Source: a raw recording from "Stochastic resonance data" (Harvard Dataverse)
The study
The authors patch-clamp single cells isolated from the rabbit sinoatrial node, the heart's pacemaker, and inject sine-wave or noise currents of different amplitudes while imaging calcium, to examine whether stochastic resonance plays a role in these cells.

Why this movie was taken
It is one of forty calcium recordings, not selected for what it shows; some may be repeat trials on one cell. The cell is in perforated-patch current clamp. No current is listed for 0-10 s (frames 1-250, its own baseline); 12.5 pA white-noise current is injected through the pipette for 10-20 s (frames 251-500). No drug is listed. Left: calcium indicator fluorescence (dye not recorded), grey, fixed contrast, gamma 0.75. Right: the same field as smoothed dF/F, black 0 to white 1.94, gamma 0.8, relative to each pixel's slowly varying 25th percentile; movement or focus shifts also show here. 500 frames, 40 ms each, 0 to 20 s, the whole recording; each averages 4 camera frames (100 per second, inferred), binned 3x3. Pixel size unknown; voltage not shown. Other cells or debris may be in view; no structure is labelled. A straight horizontal step or fine grid in the background is probably a camera artefact. Brightness is not comparable between movies.

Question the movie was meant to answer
Does the cell's calcium signal differ between the baseline and the noise period, and if so how, when and where?

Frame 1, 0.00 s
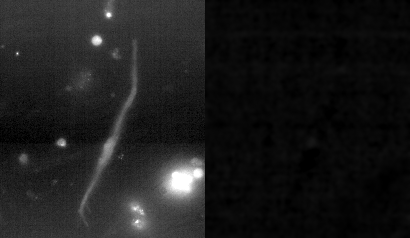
The long, thin cell crossing the field is most likely the sinoatrial node pacemaker cell under study: it tapers at both ends and thickens in one region, probably around its nucleus. The very bright rounded bodies nearby are probably dead or hypercontracted cells and debris holding much dye.

In a working pacemaker cell, known from other work, the membrane depolarizes slowly in diastole through funny current (HCN channels), calcium channels and the sodium-calcium exchanger. Ryanodine receptors on the sarcoplasmic reticulum release small local calcium puffs, and the exchanger turns that calcium into inward current. At threshold, L-type calcium channels fire the action potential and trigger release along the whole cell; SERCA and the exchanger then clear the calcium. Some isolated cells stay dormant; in guinea pig their local releases are small and poorly organized (PMC8063038). The noise current, starting at 10 s, tests whether random voltage fluctuations can lift such subthreshold activity into firing, or alter an existing rhythm.

At this moment the cell is at low, resting calcium: its dye signal is modest along its length, and dF/F is near zero except for one faint compact spot in the upper thick region, possibly a small local release. One frame cannot tell a dormant cell from one between beats.

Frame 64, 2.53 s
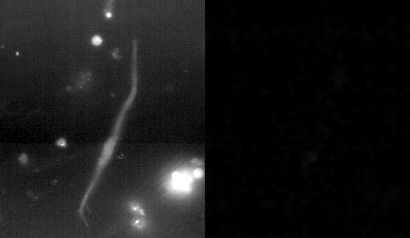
The cell stays at resting calcium through these first seconds of baseline: its dye signal keeps the same modest level from end to end, and no whole-cell transient occurs at any moment. Isolated rabbit pacemaker cells that beat do so about two to three and a half times a second (PMC3695077, PMC4313601), so the absence of any transient for 2.5 s makes this a dormant cell, at least for now, rather than one caught between beats.

The cell is not silent, though. Compact dF/F spots of about 0.1, each lasting about a tenth of a second, appear in the upper thick region at about 0.1 and 0.6 s and at the lower edge of the thick region at 1.76 s. They stand well above the flicker beside the cell and stay local. They are probably small releases from single ryanodine-receptor clusters, too weak for the exchanger to bring the membrane to threshold. Other faint patches that come and go along the cell barely exceed the flicker.

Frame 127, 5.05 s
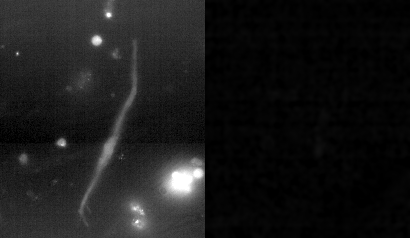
The cell remains without a whole-cell beat, but it repeats its local calcium release. At 4.21 s a compact dF/F spot of about 0.12 stands out in the upper thick region, at the site that flickered at about 0.1 and 0.6 s. It lasts about a tenth of a second, and the rest of the cell does not follow. Weaker spots lie nearby at 3.8 s and lower in the thick region at about 4.5 s.

A cluster of ryanodine receptors probably opened there, and diffusion and SERCA then cleared the calcium before neighbouring clusters were recruited. Any inward exchanger current from so small a release was apparently too little to trigger a beat. A focus shift is less likely, since neither the cell's other parts nor the debris changed with it. This supports a dormant cell whose store can still release calcium, at low rate and without coordination; by 5.05 s only flicker-level signal remains.

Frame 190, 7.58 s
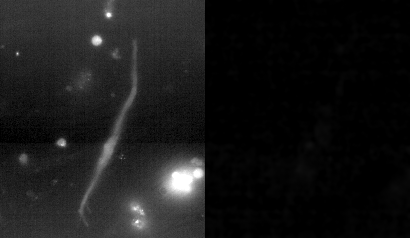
The cell stays quiet through this stretch of baseline: resting dye signal is unchanged along its length and no whole-cell transient occurs at any moment. About 7.5 s without one strengthens the reading of a dormant cell.

Local release continues, mostly from one place. Compact spots of roughly 0.1 dF/F appear in the upper thick region at about 5.2, 5.7 and 7.3 s, at or near the site of the 4.2 s event, so one ryanodine-receptor cluster there is probably opening again and again without recruiting its neighbours. A weaker spot at about 5.5 s at the lower edge of the thick region coincides with faint signal near the debris, which makes it uncertain.

Between about 6.5 and 6.85 s, and again from 7.58 s, a very faint rise follows much of the cell, only about 0.02 in dF/F, with almost none at 7.1 s between them. Scattered weak releases or a slight diffuse calcium rise could cause this, but so could tiny movement or focus changes. It is far too small to call a beat.

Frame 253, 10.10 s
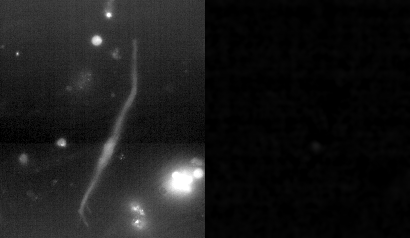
The cell ends its baseline without a single whole-cell transient, but its weak calcium activity is not random across the cell. Very faint dF/F rises, about 0.02 averaged over the cell, follow the middle and upper cell at about 8.2–8.5 s and again near 8.9 s, sinking between them and gone by 9.70 s. The debris does not change with the rise at 8.42 s, so a slight calcium rise in the cell is somewhat more plausible than movement. Diffuse weak release, or small depolarizations admitting a little L-type calcium, could explain it.

Compact spots of about 0.1 mark nearly the same site in the upper thick region at about 7.7, 8.3 and 10.10–10.18 s; a fainter patch there at 9.26 s comes with haze over the debris. One ryanodine-receptor cluster is probably releasing repeatedly without recruiting its neighbours. The last of these comes only 0.1 s into the noise current and, with similar spots before it, cannot be credited to the noise.

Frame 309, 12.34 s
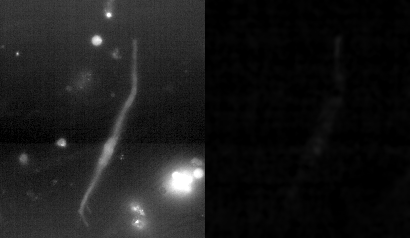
The cell raises calcium along nearly its whole length between 10.74 and 10.90 s, about 0.8 s into the noise current. This is the most complete rise so far: dF/F reaches about 0.1 at 10.82 s from the upper arm through the thick region into the lower arm, several times the faint baseline rises, without a matching change in the debris. It comes and goes within about 0.2 s. At 12.34 s a weaker, patchier rise appears over mainly the upper and middle cell.

A rise so simultaneous and brief suggests a small depolarization opening L-type calcium channels, with little ryanodine-receptor amplification; in dormant cells being driven toward firing, small voltage oscillations bring similar small whole-cell signals (PMC8063038). Noise may have provided the depolarization, but fainter rises at 6.7 and 8.42 s mean it need not have.

Compact spots at about 12.0 and 12.34 s recur where the 10.10 s spot lay, strengthening the case for one repeatedly active release site. Thin signal lingering in the outer upper arm could be slight movement.

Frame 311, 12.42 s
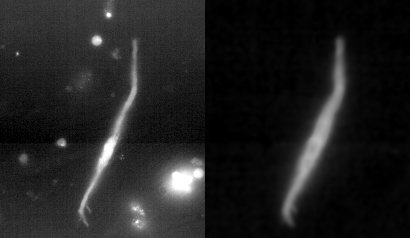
The cell fires its first clear whole-cell calcium transient, about 2.4 s into the noise current. From near baseline at 12.34 s, calcium rises along the whole cell by 12.38 s, then far more steeply to a dF/F of roughly 1 at 12.42 s, while the debris stays unchanged.

Both arms and the middle rise together, with no travelling front. This fits an action potential opening L-type channels everywhere and triggering ryanodine receptors along the cell; a calcium wave spreading from one site would be much slower. Small dimmer patches in the thick region fit a nucleus, which calcium enters late, though high resting dye there could also lower dF/F.

The patchy rise at 12.34 s, with the cell still flat at 12.30 s, is probably this beat's foot, and the local spot in it may have helped the cell to threshold. The noise probably supplied the final depolarization, but without voltage one beat cannot prove it. The cell is evidently excitable, with a releasable store.

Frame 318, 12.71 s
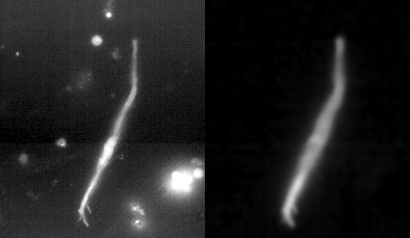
The cell holds its calcium high for about 0.3 s after the upstroke instead of relaxing, and its two halves now behave differently. The upper arm and middle peak by about 12.5 s and then sag only slightly. The lower arm keeps climbing, especially from 12.59 s, to a dF/F of roughly 1.5 at 12.71 s, while the debris stays steady.

A long depolarization that keeps L-type channels open, slow uptake by SERCA, or buffering by the dye could each sustain the plateau. The lower arm's extra rise probably reflects continued ryanodine-receptor release or weaker clearance there. It strengthens in place without a clear travelling front, so a wave is less likely. Contraction or a focus shift could contribute, but the arm's outline barely changes.

Of the dim patches in the thick region, the lower evens out by about 12.55 s, as late calcium entry into a nucleus would do. The upper one stays about 15% below its surroundings throughout; it lies where resting dye is brightest, which better explains its low relative change. Baseline held nothing resembling this slow beat.

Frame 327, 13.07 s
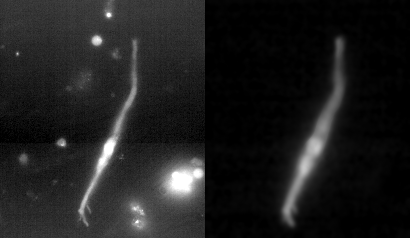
The cell begins to relax about 0.6 s after the upstroke, but its thick region gains calcium while both arms lose it. The lower arm fades from about 12.83 s, and both arms fall faster between 12.99 and 13.07 s. That late acceleration would fit repolarization closing L-type channels, leaving SERCA and the exchanger to clear calcium, though voltage is not shown.

The flare starts inside the thick region at about 12.95 s, extends toward its lower end by 12.99 s, and adds a separate upper lobe by 13.03 s that stands out at 13.07 s as the rest fades, with the debris unchanged. Late nuclear filling alone poorly explains so abrupt a rise in falling cytosolic calcium. Renewed ryanodine-receptor release around the nucleus is more likely; the upper lobe covers the site that gave the earlier local spots. Relaxation shifting this thick part in focus is a weaker alternative.

A dip separates the flare from the lower arm, which is already falling, so the release probably ignited locally and spread only within the thick region. It has not reached the upper arm.

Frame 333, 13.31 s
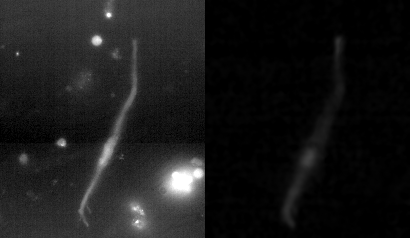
The cell clears most of its remaining calcium within about 0.24 s: dF/F falls from roughly 0.8 to 0.2 in the lower arm and from 0.3–0.5 to below 0.1 in the upper, quickest before about 13.2 s and more slowly after. The arms fall together, as expected if repolarization has closed L-type channels and SERCA and the exchanger are working unopposed. This fast clearance argues against slow SERCA uptake or dye buffering as the main cause of the earlier plateau; sustained entry or release, probably during a long depolarization, now fits better.

The upper lobe of the thick region fades by 13.15–13.19 s without recruiting the upper arm, so any local spread of release ended there. A small patch between the two former lobes outlasts its surroundings at 13.31 s. It is probably the nucleus, which exchanges calcium slowly with the cytosol, although lingering release is possible.

The whole transient lasted about 0.9 s, long for a rabbit pacemaker cell known to beat about three times a second (PMC4313601).

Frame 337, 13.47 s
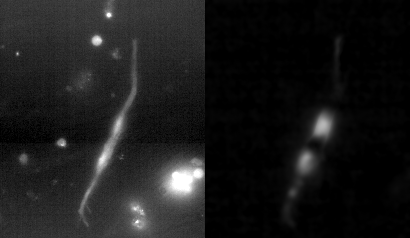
The cell now releases calcium locally at separate sites just after the beat, while both arms keep relaxing. From 13.35 s a spot sharpens in the lower thick region and grows. A second site above it is faint at 13.43 s but reaches a dF/F of roughly 1.3 by 13.47 s, when a third, small spot appears in the lower arm. The debris stays unchanged.

A depolarization should raise calcium along the whole cell, so clusters of ryanodine receptors opening on their own, probably from a well-loaded store, fit better. The strip between the two main sites stays dark, so the second probably ignited independently rather than by a wave from the first. That strip lies where the upper lobe flared at 13.07 s, so its receptors or store may simply not have recovered yet; the cell's outline has not shifted, which makes a displaced edge unlikely.

The patch I called probably nuclear at 13.31 s overlaps the first site, so lingering or renewed release now explains it better. These releases could depolarize the membrane through the exchanger, but no second whole-cell beat has followed yet.

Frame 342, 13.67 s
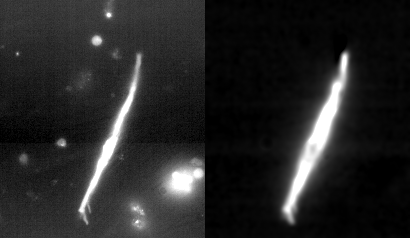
The cell fires a second, much larger beat, and this time local calcium release leads into it. Between 13.47 and 13.51 s the upper site in the thick region intensifies and the lower-arm site lengthens, while the arms farther out only begin to rise. By 13.55 s the whole cell has risen, and by 13.59 s most of it exceeds the top of the dF/F scale (1.94), with the debris unchanged.

The jump within about 40 ms, including parts far from the sites, fits an action potential better than a calcium wave. The releases probably helped depolarize the membrane through the sodium-calcium exchanger, although the noise current continued and could have supplied the final push. The upper arm lags slightly, perhaps because its release is weaker or less synchronous.

The cell also contracts: from 13.59 s its upper end draws in and the bend straightens, shortening it by roughly a tenth. The dark area beyond the tip is where the cell withdrew. The dimmer patch persisting in the thick region again fits a nucleus.

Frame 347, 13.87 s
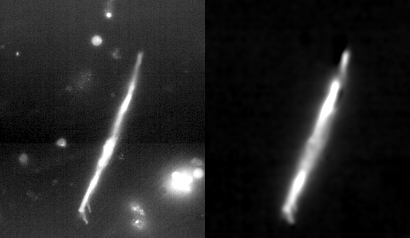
The cell starts clearing calcium from its second beat, beginning in the middle rather than in the arms. Most of the cell stays above the top of the dF/F scale until about 13.75 s, so an early decline there could be hidden. From 13.79 s the thick region and the stretch just above it fade, fastest between 13.83 and 13.87 s, while the inner upper arm and the lower arm remain near or above the limit.

SERCA and the exchanger may be removing calcium faster in the middle, or release may have ended there first because its store was partly emptied by the preceding local releases. After the first beat the thick region stayed high longest, which supports renewed release then rather than intrinsically slow clearance. The probable nucleus blends in as its surroundings fall, consistent with its slower exchange.

The cell remains shortened, with only a slight re-extension of its tip. Displacement can inflate dF/F along the upper arm, but the dye signal itself also dims just above the thick region, so the uneven decline is probably real.

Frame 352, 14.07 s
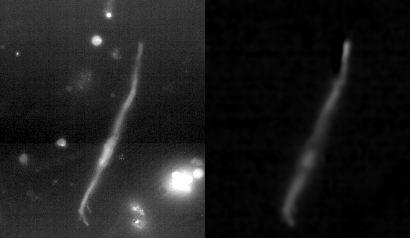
The cell now clears calcium along its whole length and relaxes. The arms, which outlasted the middle, catch up: from near or above the top of the dF/F scale at 13.87 s they fall steeply until about 13.99 s, then more slowly to roughly 0.5. SERCA and the exchanger are probably working with little opposing entry or release.

This beat is larger than the first yet declines sooner, with no long plateau. High calcium may have closed L-type channels earlier, or a more synchronous release may have emptied the store faster.

As calcium falls, the tip re-extends and the bend returns, as expected when cross-bridges detach. The arm still lies beside its resting track, so the outer arm's brighter dF/F is partly displacement.

A patch in the thick region stands out from 13.99 s because it fades more slowly than its surroundings, without growing. That fits a nucleus losing calcium late better than new release; no local release is evident yet.

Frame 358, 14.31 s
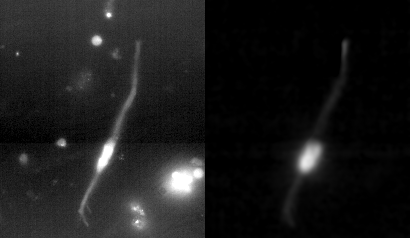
The cell starts a strong local calcium release in its thick region while both arms are still relaxing. Calcium keeps falling everywhere until about 14.19 s. A compact spot then ignites at 14.23 s, reaches a dF/F of roughly 1.2 at 14.27 s, and by 14.31 s fills most of the thick region at about 1.7, with the debris unchanged.

The release grows both ways along the cell from one origin, so ryanodine-receptor clusters are probably recruiting their neighbours as a short calcium wave. An action potential should also have raised the arms, which stay low. Ignition about 0.7 s after the second upstroke suggests that SERCA has refilled the store and the channels have recovered, much as local release followed the first beat.

The spot ignites where the slowly fading patch lay, so that patch may have included lingering release around a nucleus, which I discounted at 14.07 s. Inward exchanger current could now depolarize the cell, but no third beat has followed yet.

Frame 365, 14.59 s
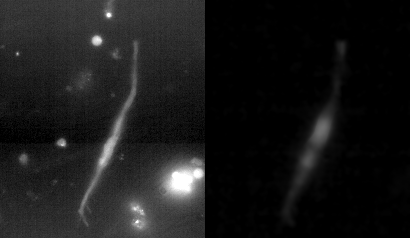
The cell spreads its local release along the middle as a short calcium wave, but no third beat follows. From the thick region, high calcium extends toward both arms. By 14.39 s it has entered the stretch above, where it peaks at 14.43–14.47 s near the top of the dF/F scale while the origin is already fading. This stepwise advance supports ryanodine-receptor clusters recruiting their neighbours, although a dip between the two sites means the upper one could have ignited partly on its own.

The wave stops short of both arms, yet both rise weakly and together as the upper site peaks: the outer lower arm, which does not move, goes from about 0.15 to 0.28. That suggests exchanger current, perhaps with the noise, briefly depolarized the whole cell and admitted a little L-type calcium, without triggering the regenerative release of a beat. In the upper arm some of the rise is displacement. Similar local release led into the second beat, so such release does not always suffice.

SERCA and the exchanger then clear calcium quickly: the upper site more than halves between 14.51 and 14.59 s. A weaker patch lingers in the thick region, possibly nuclear.

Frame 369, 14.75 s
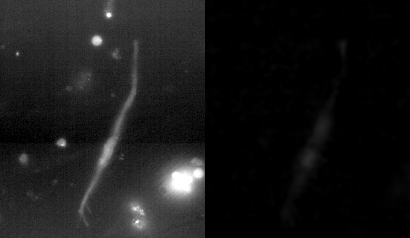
The cell clears the calcium left by its short wave and comes close to rest, still without a third beat although the noise current continues. The site above the thick region falls from a dF/F of roughly 0.7 to below 0.2 in 0.16 s, with the steepest loss before 14.67 s, and both arms sink further. SERCA is probably returning calcium to the store while the exchanger exports some, and no new release opposes them.

The patch in the thick region falls more slowly, so it overtakes the upper site at about 14.67–14.71 s and is now the strongest signal in the cell, at roughly 0.2. It fades steadily in place without sharpening or spreading, which favours a nucleus losing calcium late over renewed release. Releases have ignited beside or over this patch before, so weak lingering release remains possible.

The cell's outline is almost back to its resting shape. Faint signal left at the upper tip is probably incomplete re-extension.

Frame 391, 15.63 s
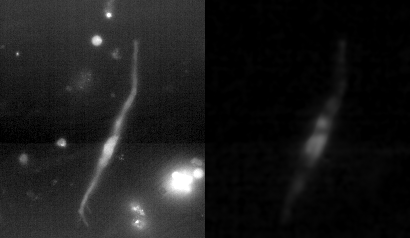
The cell reaches near-rest by 14.91 s, then resumes local release in its thick region. A compact spot at 15.03 s shifts slightly toward the upper arm and has almost gone by 15.19 s, as if one ryanodine-receptor cluster recruited only its nearest neighbours. Another, slightly nearer the lower arm at 15.35 s, broadens by 15.47 s, when a separate site appears above the thick region across a dark strip, recalling the pattern before the second beat.

That strip itself then ignites, abruptly at 15.51 s, and becomes the strongest patch, at a dF/F of roughly 0.7 at 15.59 s, while the site above strengthens and both arms rise weakly. So sudden a rise fits a fresh release there, once its receptors had recovered, better than a nucleus filling late.

The weak rise in both arms, greatest at about 15.63 s, suggests modest depolarization, perhaps from exchanger current plus noise, but could also be calcium spreading from the release. It is too small to call a third beat. The recurring releases are much stronger than those at baseline, which fits a store loaded by the two beats; noise may have started this sequence without timing each release.

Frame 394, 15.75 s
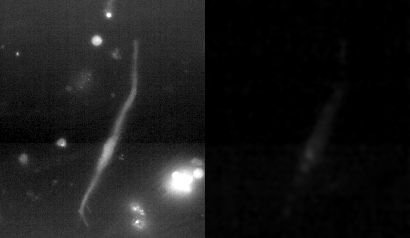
The cell clears this release quickly, and again no third beat follows although the noise current continues. In 0.12 s dF/F in the thick region falls from roughly 0.6 to about 0.2, while the upper site and both arms sink with it. SERCA is probably doing most of the work, with the exchanger exporting some calcium. Any inward current it generated evidently did not bring the membrane to threshold, although voltage is not shown.

The strip between the two sites blends in by 15.71 s as both fade, so diffusion is probably evening out what remains, with no wave running onward. The strongest patch falls as fast as its surroundings, which again argues against late nuclear filling.

Two small spots persist at 15.71 and 15.75 s, one in the lower half of the thick region and one at its lower edge, at dF/F of about 0.2 and 0.15. They are several times the flicker and near sites that released before, so weak continuing release from single ryanodine-receptor clusters is likely, though slowly clearing remnants are possible.

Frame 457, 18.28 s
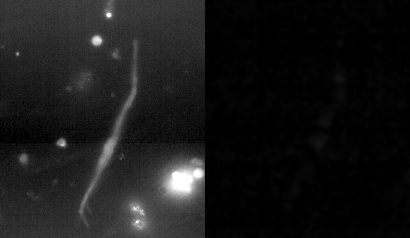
The cell does not beat again, yet it stays far more active than at baseline while the noise current continues. It has now gone some 4.7 s since the second upstroke, so noise at this strength does not sustain a rhythm here.

Local releases recur, mostly at dF/F of 0.2–0.35 against at most about 0.12 at baseline. At 16.07–16.23 s release starts in the upper thick region and steps into the stretch above, like a small copy of the 14.3 s wave. Compact spots follow at about 16.55, 16.9–17.0, 17.6 and 18.1 s, several at sites active before. Separate ryanodine-receptor clusters opening, and sometimes recruiting neighbours, would explain this.

The cell also raises calcium weakly along its whole length, both arms included, at about 16.9–17.5 s and 17.9–18.2 s, to roughly 0.05–0.1, and sinks back between. The debris does not change with it. Small depolarizations admitting L-type calcium, or many weak releases, could cause this. The resting dye signal meanwhile sits some 5–10% above its baseline level, although slight displacement may contribute. Calcium gained during the two beats probably keeps the store full and release going, with or without help from the noise.

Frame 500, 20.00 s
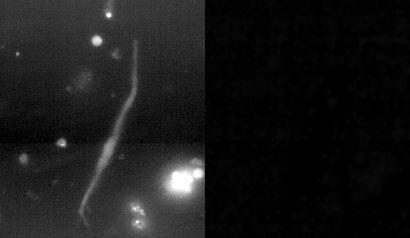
The cell ends the noise period without a third beat, but it stays active until the last half second. From about 18.4 to 18.9 s calcium is weakly raised along the cell, most evenly at 18.68 s, with compact releases of nearly 0.2 dF/F low in the thick region at 18.56 s, in its upper part at 18.68 s and lower again at 18.88 s. Only a small spot remains at 19.16 s, a weaker cell-long rise returns at 19.3–19.5 s, and the cell is flat by 20.00 s.

Small depolarizations admitting some L-type calcium, plus scattered ryanodine-receptor release, could explain this; slight movement is less likely at 18.56 s, when the debris is steady.

Across the recording, only the noise period contains beats (two, 1.1 s apart) and strong local releases, whereas baseline shows weak rises and spots. The stronger release begins with the first beat rather than with the noise: from 10 to 12.3 s the cell was little busier than at baseline apart from one brief rise. Noise probably helped a dormant but excitable cell reach threshold, without sustaining rhythm; one trial without voltage cannot exclude spontaneous firing.

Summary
This sinoatrial node cell appears dormant but excitable. From 0 to 10 s it never beats; it shows only small local releases, several from one site in the upper thick region, and very faint cell-long rises. A brief weak rise along nearly the whole cell comes at 10.74–10.90 s. At 12.38–12.42 s calcium rises along the cell together, as expected when an action potential opens L-type channels and triggers store release; it stays high for about 0.6 s, then clears by about 13.3 s. Local releases ignite in and above the thick region from 13.35 s and precede a larger beat at 13.51–13.59 s that visibly shortens the cell. Calcium then falls, presumably through SERCA and the sodium-calcium exchanger. A local release at 14.23 s spreads along the middle as a short wave; both arms rise weakly with it, but no third beat follows. A smaller release at 15.35–15.63 s also fails. Until about 19.5 s local releases and weak cell-long rises recur, well above baseline activity, and the cell is near rest at 20.00 s.

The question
Partly. The calcium signal clearly differs between periods: both whole-cell transients (12.38–13.3 s and 13.51–14.2 s) and all strong local releases (13.35–13.47, 14.23–14.59 and 15.35–15.63 s) fall in the noise period. The beats involve the whole cell, while strong local releases centre on the thick region and the stretch above it. No baseline moment shows a beat, and baseline local releases reach only about 0.12 dF/F, against 0.2–0.35 at 16–18.3 s. The cause is less clear. The first beat starts 2.4 s after noise onset, and the busier local release follows that beat rather than the onset, so calcium loading by the beats may explain it. Other recordings with the same listed current vary: in one (596) slow beats occur before any noise; in another (574), silent at baseline, a beat follows noise onset by about 0.7 s and a later train outlasts the noise. With one trial and no voltage, spontaneous firing cannot be excluded, and stochastic resonance, which needs several noise amplitudes, cannot be tested.

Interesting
First, strong local release leads into the second beat (13.35–13.51 s), yet the wave at 14.23–14.47 s raises the arms only weakly and fails. Success may depend on membrane readiness, store recovery or a chance push from the noise. The order is clear, but the cause is uncertain. Aligning voltage and injected current with calcium, with and without ryanodine, would test it.

Second, the first beat is smaller and has a plateau, whereas the second exceeds the display limit, lasts roughly half as long at half height and contracts the cell. The first may have loaded the store, making later release larger and more synchronous. I am fairly sure of the difference, less of the reason. Caffeine pulses before and after a first beat, or a store calcium dye, could test it.

Third, a strip in the upper thick region stays dark at 13.47 s while release flares on either side. The same place flared at 13.03–13.07 s, gave repeated small spots at baseline and ignites itself at 15.51 s, so it can release calcium, and at 13.47 s it was probably still recovering. A nucleus may overlap it. I am fairly sure the places coincide, less sure of refractoriness. Nuclear dye, ryanodine-receptor staining and paired local stimulation at varied intervals would help.

